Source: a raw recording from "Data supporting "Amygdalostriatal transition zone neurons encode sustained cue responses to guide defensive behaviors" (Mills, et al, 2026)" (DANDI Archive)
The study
The authors record neurons of the amygdalostriatal transition zone (ASt), between the amygdala and the tail of the striatum, in freely moving mice during a reward-tone/shock-tone task or contextual fear conditioning. They ask how these neurons represent threat and reward cues and how this relates to defensive behaviour.

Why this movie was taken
It is one of many sessions, collected to compare Drd1a or Drd2 neurons across mice and contexts; this excerpt was not chosen for its content. Male Drd1a-Cre mouse K047, about P60, is in the unconditioned (control) context on day 4 of contextual fear conditioning. A head-mounted one-photon Miniscope images a calcium indicator (not named) in Drd1a neurons; it brightens with activity. Left: fluorescence, mostly out-of-focus glow, fixed contrast. Right: change from each pixel's baseline (30th percentile in this clip), smoothed (also over 3 frames), diffuse background subtracted; active cells appear as bright spots, and paired light and dark edges are residual motion. The clip lasts 59.57 s (178 frames, about 0.33 s apart, each averaging 5 raw frames) and starts 55 s into the recording. The movie was motion-corrected by the authors; bleaching is uncorrected. No stimuli are logged, behaviour is not shown, scale is unknown, and orientation may be rotated or mirrored.

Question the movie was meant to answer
What activity, if any, do Drd1a ASt neurons show in the control context, and where and when does it occur?

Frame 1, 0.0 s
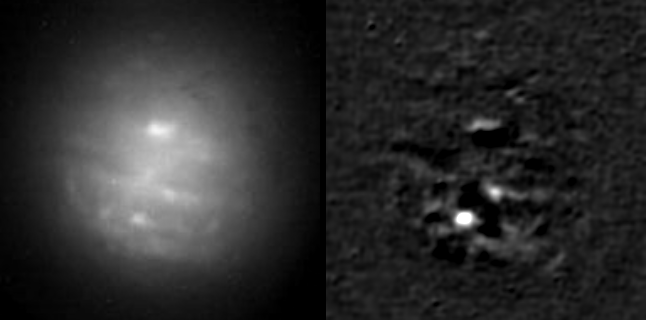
The Drd1a neurons of the ASt are probably mostly GABAergic spiny projection neurons, as in neighbouring striatum. In striatum, such cells rest at hyperpolarised potentials and fire sparsely, when enough glutamatergic input from cortex, thalamus or amygdala converges on them. Dopamine at D1 receptors raises cAMP and makes them more responsive to that drive. Spiking opens voltage-gated calcium channels, and the indicator turns the calcium entry into a brightening that outlasts the spikes. The recording asks how much of this firing occurs in a context never paired with shock, giving a baseline for threat-related activity.

At this moment the population is mostly quiet, with one neuron clearly active: a compact, soma-like spot stands far above its own baseline and matches a small bright cell in the raw fluorescence. A weaker spot nearby, with a faint streak beside it, may be a second active cell, though tissue displacement could contribute. The brightest raw patch, farther from these two, shows paired light and dark edges, so it is better read as a shifted, steadily bright structure than as firing. The diffuse glow probably mixes out-of-focus somata and neuropil. One frame cannot show whether the active cell's calcium is rising or already being cleared.

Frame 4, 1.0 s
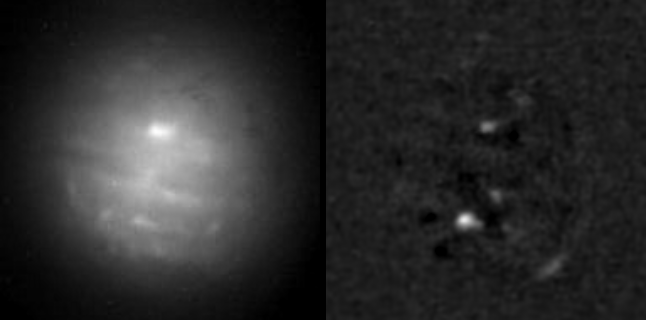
The active neuron is probably past its firing peak and clearing calcium: its soma signal falls to under half over the second but stays well above baseline. If spiking has slowed or stopped, pumps and exchangers in the plasma membrane and ER are removing calcium, and the indicator follows with a lag as it releases bound ions. The weaker neighbour falls to about a third, so the two cells may have shared a recent burst of input. The tissue settles from a clear shift over the same second, but that shift accounts for only a small part of either soma's starting signal, so both declines are mainly calcium.

As the tissue comes back into place, a compact spot appears on the steadily bright structure, so a cell there may itself be gaining calcium. An elongated signal near the edge of the active region strengthens early, then weakens, and could be a briefly active cell or process. Apart from these, no new neuron clearly joins in, which fits sparse firing.

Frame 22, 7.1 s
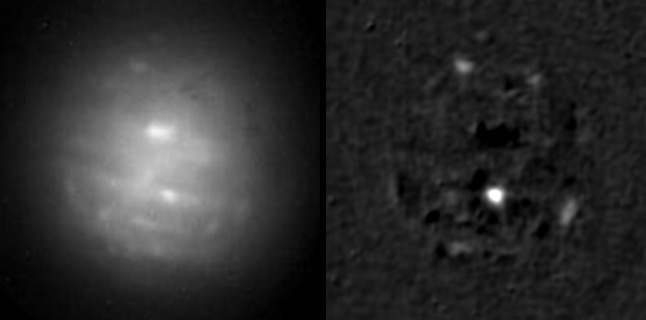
Firing passes among different Drd1a neurons in turn rather than rising across the population. The first active neuron keeps dimming, nearly reaching baseline by 4 to 5 s, which fits calcium clearance after its burst. The steadily bright structure peaks at about 1.3 s while the tissue is aligned and is back down by 3 s, probably a brief calcium event in a cell with high resting fluorescence. A central neuron flares at about 2 s, with a fainter, more diffuse source rising beside it, and both are weak a second later. The weaker neighbour from the start then brightens at about 4 s, fades to near background by 6 s, and becomes the strongest cell at 7.1 s, now clear in the raw fluorescence. Its second rise probably reflects a new, larger burst of spikes, and its separate timing weakens my earlier suggestion of input shared with the first cell.

An elongated source at the edge lights up at about 6 s and is already fading, while a cell at the far side of the field appears at 7.1 s, with a faint raw counterpart. Such staggered events suggest that each neuron receives its own combination of inputs, though unseen behaviour could be driving the sequence. The steadily bright structure now sits below its own baseline, which shift or low ongoing activity could produce; it is not evidence of inhibition.

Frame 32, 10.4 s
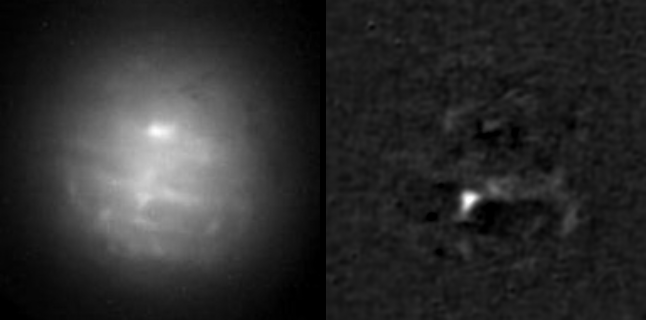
The Drd1a neurons fall almost silent together, then another one fires. The strongest cell holds its brightness to about 7.7 s, then fades over roughly 2 s to near baseline, as expected if its burst ended and calcium was pumped out. Displacement is a poor explanation, because the fade continues smoothly while motion edges are small. The far-side cell and the elongated source also decay, while a cell on the opposite side of the field peaks at about 7.4 to 7.7 s and is nearly gone by 9.4 s. The steadily bright structure recovers part of its deficit as the tissue settles.

By 10.4 s, a source beside the previously strongest cell has risen sharply within about 0.6 s, with a small counterpart in the raw fluorescence. It is probably a neuron starting a burst, whose rapid calcium entry contrasts with the slower clearance just seen. The tissue has moved very little, far too little to make a soma this bright, so the rise is mainly calcium. Its wedge shape could include a proximal dendrite, while the fainter light and dark band beside it may still owe something to movement.

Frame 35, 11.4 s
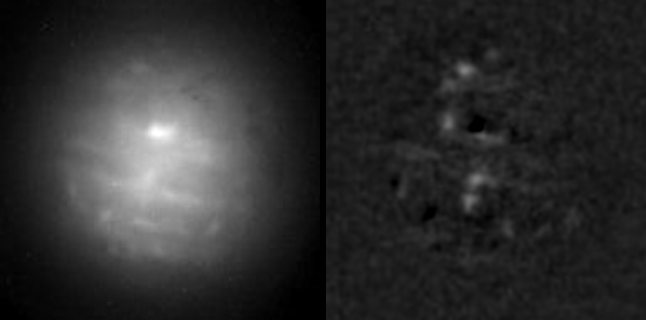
The neuron that had just begun to fire was only briefly active. Its signal is already falling by 10.8 s and drops to about a third of its peak by 11.4 s, so calcium clearance now exceeds entry. I called this the start of a burst, but it was a short one. The light and dark bands beside it fade over the same second, but the tissue moves too little for its return to explain the soma's decline.

Activity is now weaker and spread over several sites, and two of them have fired before. The source that emerges and persists next to the fading neuron lies where the central neuron flared at 2 s, so that cell is probably taking up calcium again. Beyond the steadily bright structure, a compact spot appears at 11.1 s and strengthens by 11.4 s, with a faint raw counterpart and no dark partner. It sits on the far-side cell of 7.1 s, so that neuron has probably fired a second time. A source beside the steadily bright structure also brightens. It is better explained as a weak cell than as displacement, although the structure's own deficit and light edge still look like shift.

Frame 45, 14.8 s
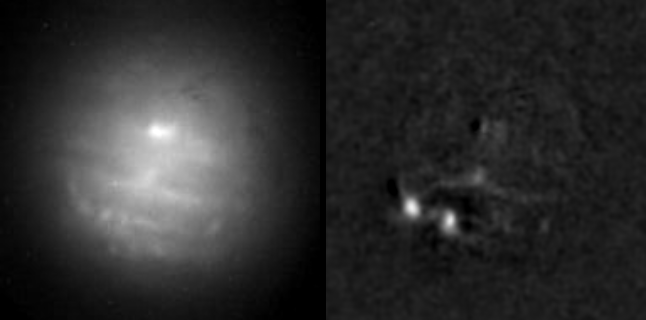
Firing moves twice, first to a Drd1a neuron that has fired before and then to a new pair. The central neuron that flared at 2 s becomes a strong, compact soma-like signal, bright by 12.1 s and matched by a brighter spot in the raw fluorescence. It then dims to about 14.1 s and leaves only a weak remnant, more slowly than after its first flare, so further spikes probably prolonged this burst. The diffuse source that accompanied it at 2 s, perhaps a deeper cell, rises with it again and is nearly gone by 14 s. Rising together twice makes some shared input to these two more plausible. The far-side cell fades by 13.1 s, so its firing was brief.

By 14.8 s, two compact sources near the edge of the active region have risen strongly together within 0.7 s, with raw counterparts. The dark patch beside one and the fibre-like streaks come with only a small tissue shift, too small to produce either soma, so both are probably firing. Shared excitatory input could recruit them together, although a single joint onset could also be coincidence.

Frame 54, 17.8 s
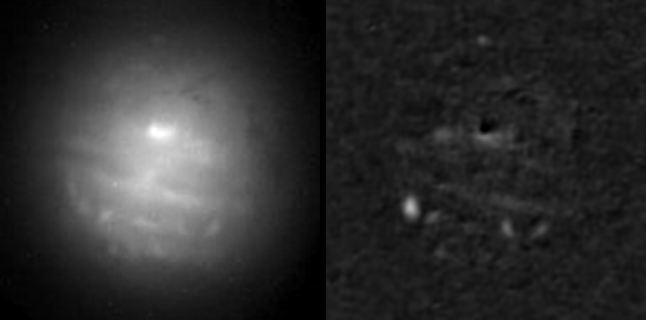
The two neurons that rose together now part ways, so any shared drive did not keep them firing alike. One peaks at about 15.1 s and then dims gradually, to half in roughly 2 s, but is still the strongest cell at 17.8 s. Its slow decline probably reflects a large calcium load, continued spikes or both. Its partner fades to half in about 0.7 s and leaves a weak remnant by 16.5 s, as expected after a shorter burst. The dark surround and fibre-like streaks fade too, but the tissue moves too little to have made either peak.

Other Drd1a neurons contribute only weakly. Two small sources farther along the same edge persist unevenly, and a compact far-side spot appears by 16.8 s and is fading by 17.8 s, probably a brief firing event. A diffuse source beside the steadily bright structure emerges late, but the structure's light-dark edge also strengthens, so displacement could explain it.

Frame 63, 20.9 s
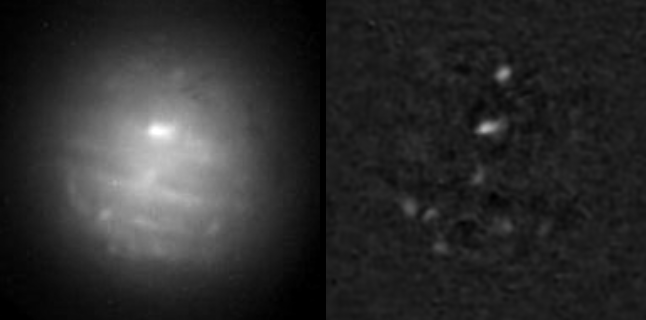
The long-firing edge neuron is still winding down: its signal dims through 20.9 s but stays above baseline, about 6 s after its peak. The first active cell lost half its signal in about 1 s and this one took about 2 s, so a larger calcium load or occasional further spikes probably prolong its signal. Its weak neighbour changes little.

Elsewhere firing is brief. A compact source between the far side and the steadily bright structure is faint at 18.2 s, clear at 18.8 s and nearly gone by 19.9 s. It has no dark partner, and a faint thin line runs from it at onset and soon fades, probably one of its processes, so this is best read as a short burst in another Drd1a neuron. The population is then quiet until a new far-side soma-like spot appears by 20.9 s, with a faint raw counterpart, probably recruited by its own input.

The steadily bright structure brightens at the same moment, from 20.5 s. The tissue has barely moved, and the rise remains when that movement is allowed for, so this is probably a real, small calcium event in a cell there, as at 1.3 s.

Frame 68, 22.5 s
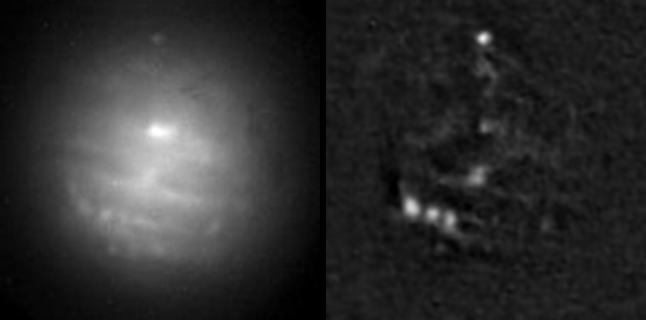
Several Drd1a neurons become active almost together after a brief lull, the broadest near-synchronous rise so far. Until 21.9 s the population quietens: the far-side cell fades within about 1 s, as expected after a short burst, and the edge cells dim to weak remnants.

From 22.2 s a soma-like spot brightens farther out on the far side, where a weak spot appeared at 16.8 s, and three compact edge sources in a row brighten strongly by 22.5 s. The outer and inner members of the row are the pair that rose together at 14.8 s, so they now share an onset for the second time. The central neuron joins last. The far cell is newly visible in the raw fluorescence, and a faint thin line leads away from it, possibly a dendrite filling with calcium. Shared excitatory input could recruit these cells. In dorsal striatum, nearby projection neurons are co-active more often than distant ones [PMC12844889], which would fit the edge row. Streaks and a dark patch show that the tissue also moves, but by too little to create these somata; the movement may instead accompany whatever drives them.

The steadily bright structure loses its rise by 21.9 s, then regains a light-dark edge as the tissue shifts.

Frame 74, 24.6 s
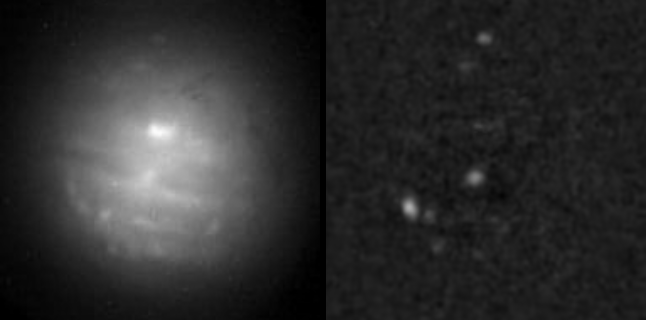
The near-synchronous rise was real firing in several cells: three Drd1a neurons still hold raised calcium at 24.6 s, after the motion bands that peaked around 23 s have almost gone. The far-side cell, the outermost edge cell and the central cell persist as compact somata, so displacement cannot explain their signal. A common excitatory drive is plausible, though the mouse's own movement could accompany both the firing and the tissue shift.

The cells do not follow one time course. The middle edge cell peaks near 22.9 to 23.2 s, with a distinct raw counterpart, falls to half in about 0.7 s, and is back at its earlier weak level by 24.6 s. The central cell peaks slightly later and loses its tail as the tissue settles, so the tail was probably partly displacement. The outermost edge cell declines slowest, perhaps through continued spiking. The third edge source clears within about 1 s, much as it did after 14.8 s. Displacement predicts almost nothing at that spot, so it too probably fired a short burst.

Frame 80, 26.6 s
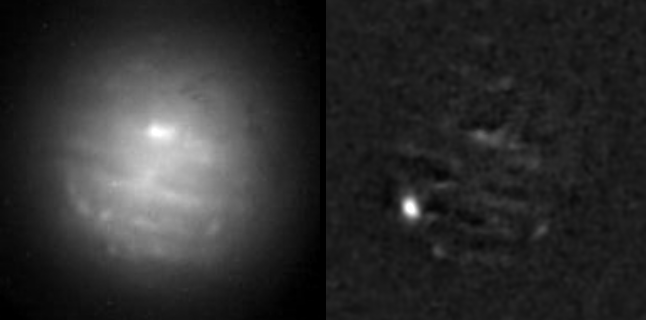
The shared episode ends cell by cell, and one edge neuron then fires a new burst on its own. The central cell clears its calcium first, dropping to near background by 25.2 s, while the far-side cell lasts until about 25.6 s. The outermost edge neuron dims slowly but never reaches baseline, then climbs steeply between 26.3 and 26.6 s to become the strongest cell. Fresh spiking onto calcium left from its earlier activity would explain this. The cell stays compact and in place, and although dark patches and streaks appear around it, the tissue shift is far too small to matter for a rise this large.

Its middle neighbour brightens only slightly at 25.9 s and fades as the outer cell surges, so the two are not driven alike. A soft, round source beside the steadily bright structure comes and goes within about 1 s, perhaps a brief event in a deeper neuron. The structure's own light band grows with a dark edge, again suggesting displacement.

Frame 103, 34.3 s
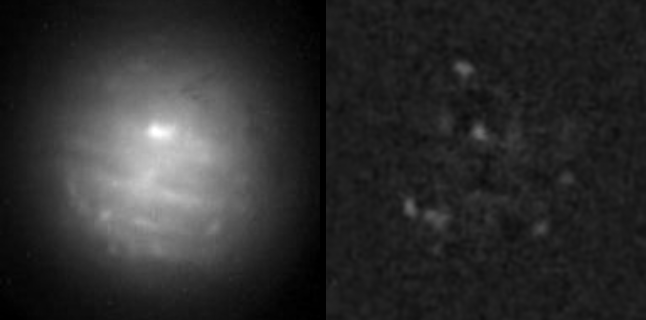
The outermost edge neuron completes a real burst and then winds down slowly. Its raw fluorescence peaks at 26.9 s, roughly twice the level reached near 23 s, and falls to half in about 2.4 s while the surrounding streaks fade. It is still slightly raised at 34.3 s. Most other cells lose half their signal in about 1 s or less, so a large calcium load, occasional further spikes, or both, probably prolong this one.

As it declines, other Drd1a neurons contribute smaller, staggered events, mostly at places that have been active before. The elongated source first seen near the edge at about 1 s brightens again near 29.6 s and is gone by 33.0 s. The third source in the edge row flares near 30.3 s with little motion banding, its third event, which makes it a credible neuron. The outer far-side cell also fires again weakly at about 30.6 s, and the middle edge cell is clearer at 32 to 33 s.

At the steadily bright structure, the light-dark band gives way by 29.3 s to a compact spot without a clear dark partner, which could be weak activity or a sustained shift. By 34.3 s the far-side neuron beyond it, active at 7.1 and 11.4 s, begins to brighten again.

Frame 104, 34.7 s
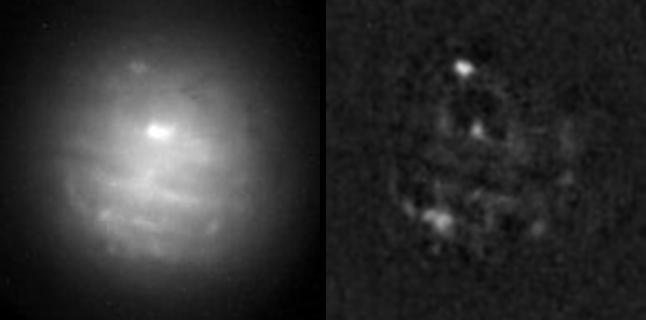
The far-side neuron beyond the steadily bright structure is firing its strongest burst so far. It was active at 7.1 and 11.4 s, and its signal now nearly triples within a third of a second to make it the strongest source. It stays round and in place, with a soma-like counterpart visible in the raw fluorescence. Calcium entry still appears to outpace clearance, although the smoothing hides the exact onset.

Two adjoining sources in the edge row, the middle and third cells, brighten together within the same second. They also rose together at 22.5 s, so some input common to these two neighbours is plausible. The outermost edge neuron, which rose with them then, does not join and keeps fading toward baseline, so the row is not driven as one. Tissue shift, marked by renewed dark patches and faint streaks, probably exaggerates that fading a little but predicts no rise in the pair. The compact spot at the steadily bright structure persists, but a stronger dark surround keeps displacement plausible there.

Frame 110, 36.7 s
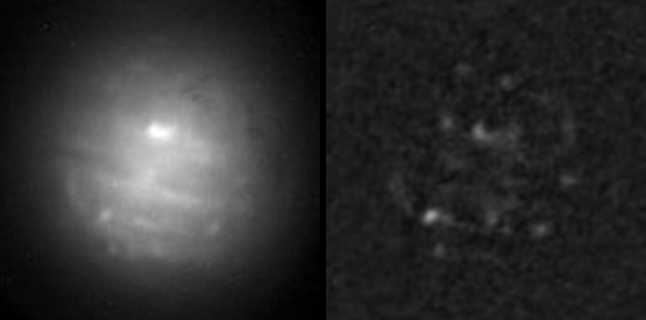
The neuron beyond the steadily bright structure has finished a short burst. Its signal peaks at 35.0 s, then falls smoothly to a faint remnant by 36.7 s. It halves in about 0.7 s, much as after its burst at 11.4 s, and the soma stays round and in place, so calcium extrusion after spiking stops is the likely cause.

The adjoining edge pair also peaks near 35.0 s, which makes brief shared excitation more plausible, but the two then diverge. One member falls to about a quarter of its peak by 36.7 s, while the other stays compact, matches a raw bright spot and is now the strongest cell. This second cell cleared a larger signal within about a second after 23 s, so slow clearance or a large load cannot explain its persistence; it is probably still spiking. A dark band across the tissue deepens until about 35.7 s as these signals fall, then disappears by 36.3 s, so movement does not simply track their decline.

A small source beside the steadily bright structure appears by 36.0 s and soon weakens, perhaps a brief firing event. The structure's own compact spot dims into a hooked edge, which again favours displacement there.

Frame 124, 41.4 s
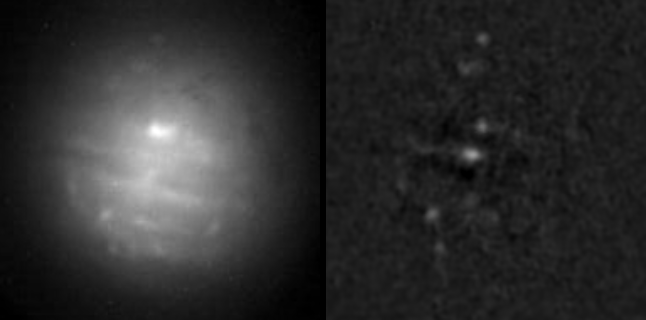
A central Drd1a neuron next to the persistent edge cell fires a strong, brief burst out of a near-silent population. By 38.4 s little besides the edge cell remains active. The central source then surges within about 0.6 s, stays strongest at 39.7 s with a raw counterpart, and is a weak remnant by 40.7 s. It has the place and wedge shape of the cell that fired at 10.4 s, and again loses half its signal in about 0.7 s, so the same neuron has probably fired a second short burst. Dark bands fade around it over the same second, but the tissue shift is too small to have made much of its signal. Two small far-side sources rise with it, one of them the cell that fired at 35 s, so brief shared excitation is possible.

The edge neuron dims slowly throughout, suggesting occasional further spikes. By 41.4 s a compact source appears between the steadily bright structure and the now-silent central cell. It could be a newly active neuron: it has a dark patch and streak beside it, but little tissue shift accompanies its rise. The outer far-side cell is also weakly active again.

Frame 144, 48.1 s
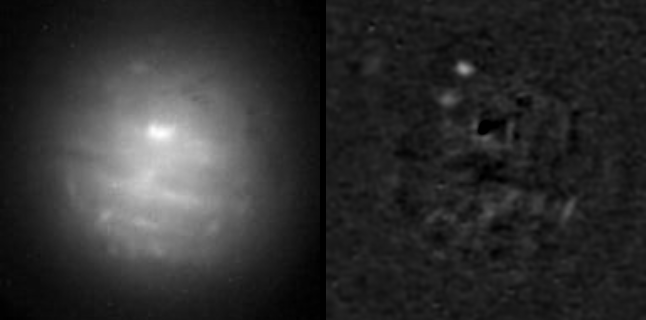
The Drd1a population falls quiet, then firing passes to an elongated cell near the edge of the active region and later to a pair on the far side. The source seen at 41.4 s fades with its dark patch by 42.4 s; a short burst remains likely, since the tissue barely moved. The outer far-side cell is quiet too. The outermost edge neuron shows a small event near 43.2 s that halves in under a second, so its long declines after bigger bursts need not mean that it clears calcium slowly. The long-active middle edge neuron returns to near baseline by about 44.8 s.

The elongated source that fired at 6 s is bright again at 43.8 to 44.8 s, then fades to a faint remnant by 47.1 s. This decay, with a faint raw counterpart, fits calcium clearance after a burst. The third edge source flares briefly at 46.4 s.

Two far-side neurons, active separately at 18.8 and 35 s, then rise together from 47.1 s, with raw counterparts. One is already dimming at 48.1 s while the other stays strong, so shared input may have started both bursts but not set their lengths. The steadily bright structure's sudden deficit, with light edges and streaks, indicates tissue shift rather than inhibition, but it develops after these onsets.

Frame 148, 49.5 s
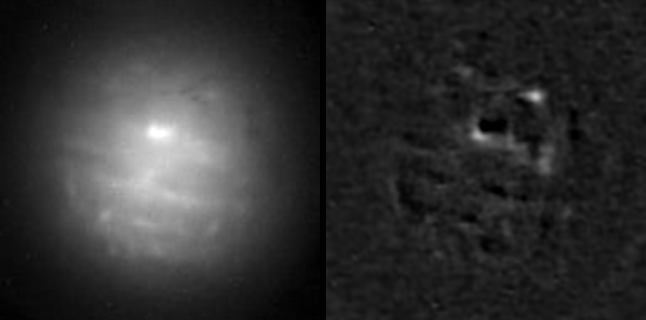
The two far-side Drd1a neurons stop firing and are clearing calcium. The weaker one is near background by 48.8 to 49.1 s, while the stronger falls to a small remnant over about a second, the same pace as after its earlier bursts. Their bursts were probably short. Movement does not explain the decline, because the tissue stays displaced as they fade: the steadily bright structure keeps its deep deficit and gains a stronger light edge.

As they fade, a compact source beyond that structure emerges at 48.8 s and becomes the strongest signal by 49.5 s. A newly recruited neuron would brighten this quickly, and there is a faint raw counterpart. The source tapers into an adjoining dark patch, and a dark, vessel-like streak lies beside it in the raw fluorescence, so the tissue shift contributes something. The measured displacement accounts for only about an eighth of the signal, however, which favours firing. A softer, two-part source nearby rises in parallel, which fits either shared excitation or a shared contribution from the shift.

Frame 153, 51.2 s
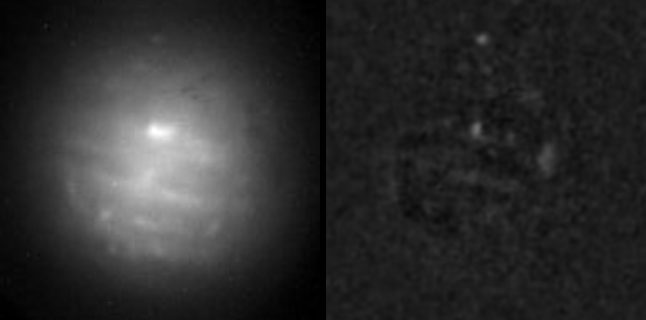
Two sources that rose together decline at different rates, and both now look like neurons clearing calcium. The compact source beyond the steadily bright structure fades from 49.8 s to almost nothing at 51.2 s. It had already lost about half its signal by 50.5 s, while the tissue was still displaced, so a short burst explains it better than a shifted edge.

The softer source consolidates into one oval by about 50.1 s, then dims slowly and remains clear at 51.2 s with no dark partner. It is probably a Drd1a neuron slightly out of focus, with calcium still being cleared or topped up by further spikes.

Farther out, a small soma-like spot appears at 50.8 s and persists at 51.2 s, with a faint raw counterpart. It emerges as the motion fades and lies where the outer far-side cell fired at 22.5 and 30.6 s, so that neuron is probably active again. The compact remnant beside the steadily bright structure could be an active cell or residual shift. Overall, the population is nearly quiet again.

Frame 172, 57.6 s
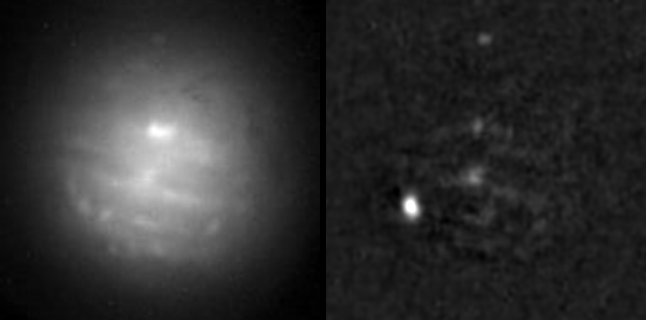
The outermost edge neuron fires the strongest burst of this interval. It shows little signal at 55.5 s, dominates by 56.5 s, dims by about a third in the raw fluorescence by 57.2 s and has stopped falling by 57.6 s, probably because spikes are topping up its calcium. A thin line between it and the central neuron lights up at its onset and is gone by 56.9 s while the soma stays bright. The tissue is almost still then, so the line is probably a dendrite or axon: a thin process has little volume and clears calcium faster than a soma. The central neuron rises just before the edge cell, fades by 56.9 s and is rising again at 57.6 s, so it is probably firing too.

The outer far-side cell fires two bursts, near 54 and 56.2 s, with a faint line beside it both times that could be one of its processes. Its second burst begins with the edge cell's, so brief shared excitation is possible.

Earlier, the soft oval fades by 53.2 s, another compact cell is briefly active around 52.2 s, and the middle edge neuron flares at 53.5 s and is nearly gone by 54.9 s. The spot beside the steadily bright structure persists through the quiet tissue at 54.5 s, making an active cell there more credible.

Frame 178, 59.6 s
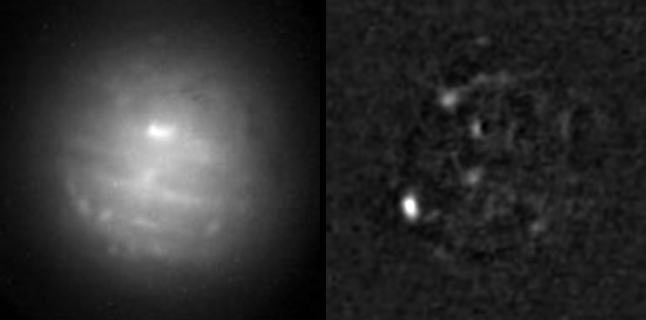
The edge neuron fires again before it has cleared its calcium. Its raw fluorescence jumps by 57.9 s and peaks at about 58.2 s, roughly a third higher than in the burst just before, as fresh calcium entry adds to what remained. A dark patch beside it deepens at the same time, but the tissue shift is too small to account for the rise. It then dims gradually but is still the strongest cell at 59.6 s, fitting a large calcium load or continued spikes.

The central source brightens again and outlasts its streak, gone by about 59 s, which supports its being a neuron; it is weakening by 59.6 s. The outer far-side spot keeps fading. The spot beside the steadily bright structure gains a sharp dark partner, bringing displacement back as the likelier reading there.

By 59.6 s, a compact source emerges beyond that structure, at the site that fired at 18.8 and 47.5 s. The thin curved line running from it also appeared at both of those onsets, without matching tissue shift, so this is probably the same neuron with one of its processes filling with calcium. The clip ends before its decay can be seen. Activity remains sparse and mostly staggered.

